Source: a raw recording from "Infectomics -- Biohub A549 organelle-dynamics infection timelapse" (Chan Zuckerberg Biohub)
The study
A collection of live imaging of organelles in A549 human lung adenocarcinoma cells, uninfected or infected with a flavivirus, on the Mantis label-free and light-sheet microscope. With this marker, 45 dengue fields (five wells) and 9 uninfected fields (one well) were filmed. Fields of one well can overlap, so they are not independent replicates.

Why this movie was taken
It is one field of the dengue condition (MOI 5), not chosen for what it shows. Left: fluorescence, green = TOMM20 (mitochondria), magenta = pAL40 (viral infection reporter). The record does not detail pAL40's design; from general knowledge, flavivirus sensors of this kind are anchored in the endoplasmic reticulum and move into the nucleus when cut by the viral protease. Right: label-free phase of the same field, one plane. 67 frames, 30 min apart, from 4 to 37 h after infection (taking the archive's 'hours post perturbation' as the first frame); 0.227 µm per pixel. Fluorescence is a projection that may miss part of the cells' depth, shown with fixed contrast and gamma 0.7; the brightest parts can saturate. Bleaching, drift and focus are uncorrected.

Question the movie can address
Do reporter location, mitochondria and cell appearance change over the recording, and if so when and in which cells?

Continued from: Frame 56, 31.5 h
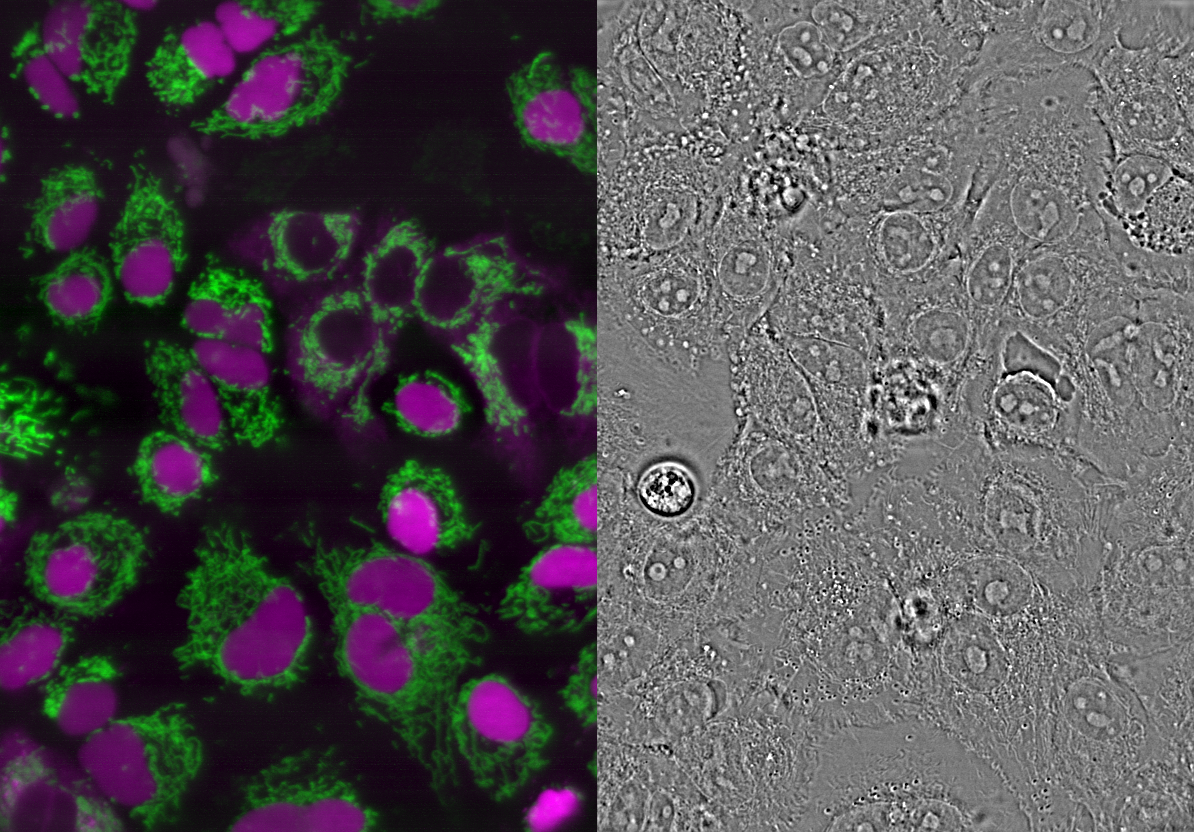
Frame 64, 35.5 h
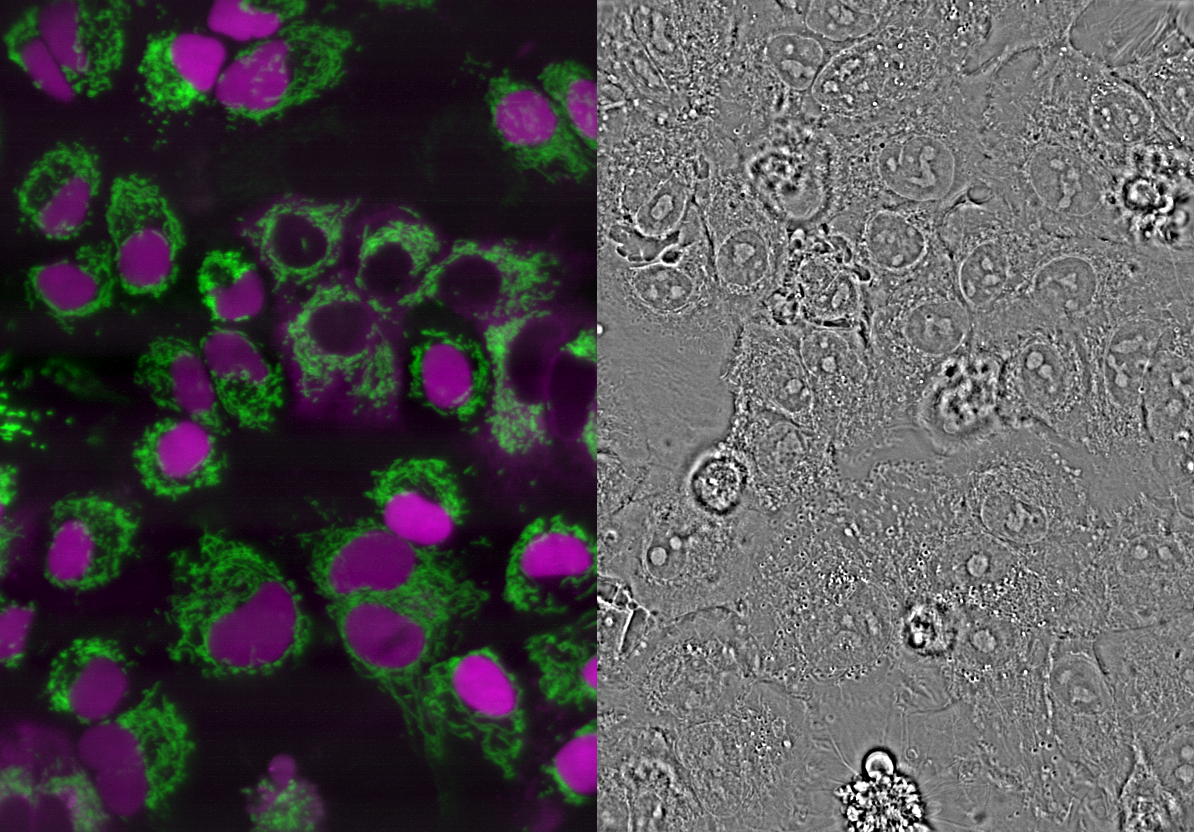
Two more reporter-positive cells die, at the lower edge and lower side corner. The lower cell of the granule-rich pair is still flat at 34.5 h, with a pAL40-filled nucleus and mitochondrial network, but by 35 h it is a blebbing mass. By 35.5 h it has clumped TOMM20 and a small pAL40 body, perhaps a nuclear fragment, as expected in apoptosis. The corner cell, long one of the brightest nuclei, dies differently: its edge becomes folded or vacuolated by 33.5-34.5 h, and by 35 h pAL40 spills into its cytoplasm and then fades, as if nuclear envelope and plasma membrane fail. A cell near the upper side edge also turns into a blebbing cluster between 34 and 34.5 h. It had almost no TOMM20 or pAL40 signal beforehand, so not every death can be tied to reporter release.

Contraction again proves reversible: the cell below the cluster of four respreads by 33 h with an intact mitochondrial ring, and a lower-side cell beaded at 33-34 h flattens by 35.5 h. The upper gap-edge daughter contracts by 35-35.5 h, compacting its mitochondria and pulling away from the cell below it; its fate is open.

The binucleate cell keeps filled, though dimmer, nuclei and filamentous mitochondria. The cluster of four and dark pair still exclude pAL40 from their nuclei, suggesting no effective protease activity there yet.

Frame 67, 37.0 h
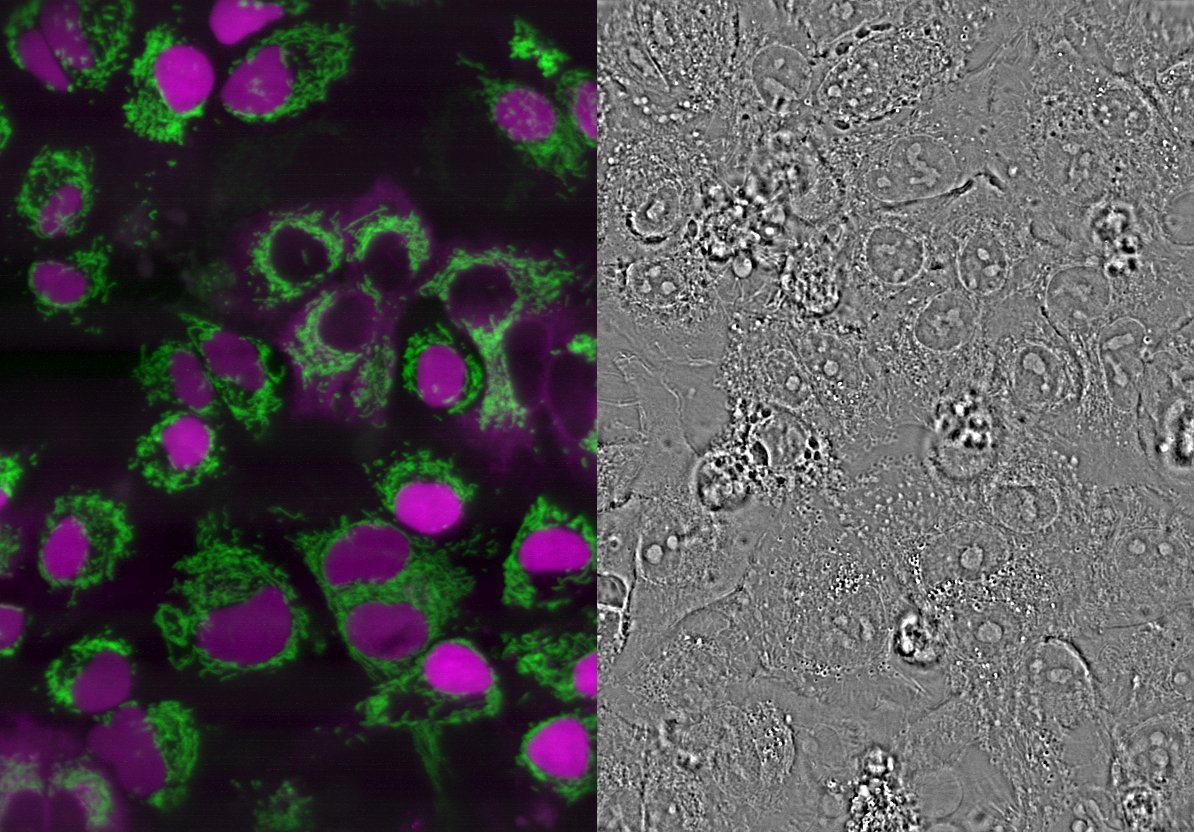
Two more neighbouring reporter-positive cells die almost together, bringing the followed deaths with earlier nuclear pAL40 to nine. The contracted cell beside the cluster of four, whose fate was open, loses nearly all TOMM20 and pAL40 by 36 h and shrinks into a refractile body. Its neighbour, still flat with a filled nucleus and filamentous mitochondria at 35.5 h, becomes a blebbing cluster over the same 30 min, so contraction is not a necessary warning. Apoptosis is likely. The lower-edge dead cell loses its pAL40 body by 36.5 h and balloons, suggesting late membrane failure.

A cell beside the gap, probably the sister of the one that died there at 29.5-30 h, turns beaded by 36.5-37 h around an intact reporter-filled nucleus; its fate is unknown when recording ends.

The binucleate cell keeps filamentous mitochondria and filled nuclei, though their pAL40 is now well under half its 26 h level, only part of which general dimming explains. The cluster of four still excludes pAL40. Overall, nuclear entry begins hours before the first deaths, and mitochondria collapse only as cells die. Two uninfected fields show neither sustained nuclear filling nor a build-up of dead cells, so infection probably drives both, but no marker here shows how a given cell died.

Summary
In these A549 cells, pAL40 moves from the cytoplasm into most nuclei, probably because dengue protease frees it from the ER as viral protein accumulates. At 4 h it lies mainly in cytoplasmic haze and puncta. The binucleate cell gives a candidate signal at 8 h and a stronger one by 10 h; other cells clearly follow from 10-12.5 h, and most nuclei are filled by 18 h. A similar ER-anchored sensor began entering nuclei at about 8 h and reached half its maximum at about 14 h in other dengue-infected cells (PMC9640912). Two uninfected fields show no sustained filling.

Activated cells keep moving and dividing. In mitosis their pAL40 disperses, then refills daughter nuclei within about an hour, consistent with re-import of soluble reporter. Mitochondria clump in mitosis and recover, and they shift around nuclei in interphase without general collapse.

The first followed death occurs at 23.5-24 h. By 37 h nine cells with earlier nuclear pAL40 have died, probably mostly by apoptosis, typically collapsing within one or two frames. The binucleate cell survives with nuclear reporter throughout, although that signal fades after about 26 h. Contraction alone often reverses, so it predicts death poorly.

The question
The movie answers this partly. Reporter relocation is clear: compare 4, 10 and 18 h, with the contrasting daughter pairs at 13-15 h separating activation from nuclear reassembly. The cluster of four, the dark pair and the pAL40-rich pair in the lower corner still have dark nuclei at 26.5 h, and visible members do at 37 h.

Mitochondria change position and spread, but persistent filaments in reporter-positive cells at 18, 26.5 and 37 h argue against early widespread fragmentation. In other work dengue protease cleaves mitofusins and impairs fusion (PMC4696832); such finer changes would escape this projection. Both signals dim from 26 h, partly through imaging, since TOMM20 dims in uninfected fields too. Cell appearance changes most through mitosis, reversible contraction and, from 24 h, collapse (24, 25.5, 28.5, 35 and 36 h). The two uninfected fields stay largely free of dead cells, which supports an effect of infection, but they come from one well. Without infection staining or a cleavage-dead reporter, cleavage and the cause of each death remain inferred.

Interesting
1. Reporter-negative cells remain together among positive neighbours. The cluster of four, from one punctate pair, the adjacent dark pair and the corner pair keep cytoplasmic pAL40; each pair of sisters agrees. Low expression does not explain it, because several are rich in reporter. They may have escaped infection, or they may share antiviral resistance or a poorly cleavable reporter. The pattern is secure, its cause unknown. Lineage tracking with staining for viral RNA, NS3 and interferon-induced proteins would test this.

2. Daughters probably inherit freed reporter, so a bright nucleus may record past cleavage rather than current protease activity. I am fairly confident of the refilling, less so of its source. Adding a protease inhibitor just before mitosis, alongside a cleavage-dead reporter, would separate inheritance from new cleavage.

3. In the upper cell of the granule-rich pair, refractile bodies disperse and become fewer between 4 and 26.5 h, while its neighbour keeps a dense rim until at least 23 h. If they are lipid droplets, they may be consumed; dengue induces lipophagy in other work (PMC3185800). Confidence is low, because flattening, focus, separation of the two cells or normal metabolism could also explain it. Lipid dyes in matched infected and uninfected cells, with lipophagy or lipase inhibitors, would test this.

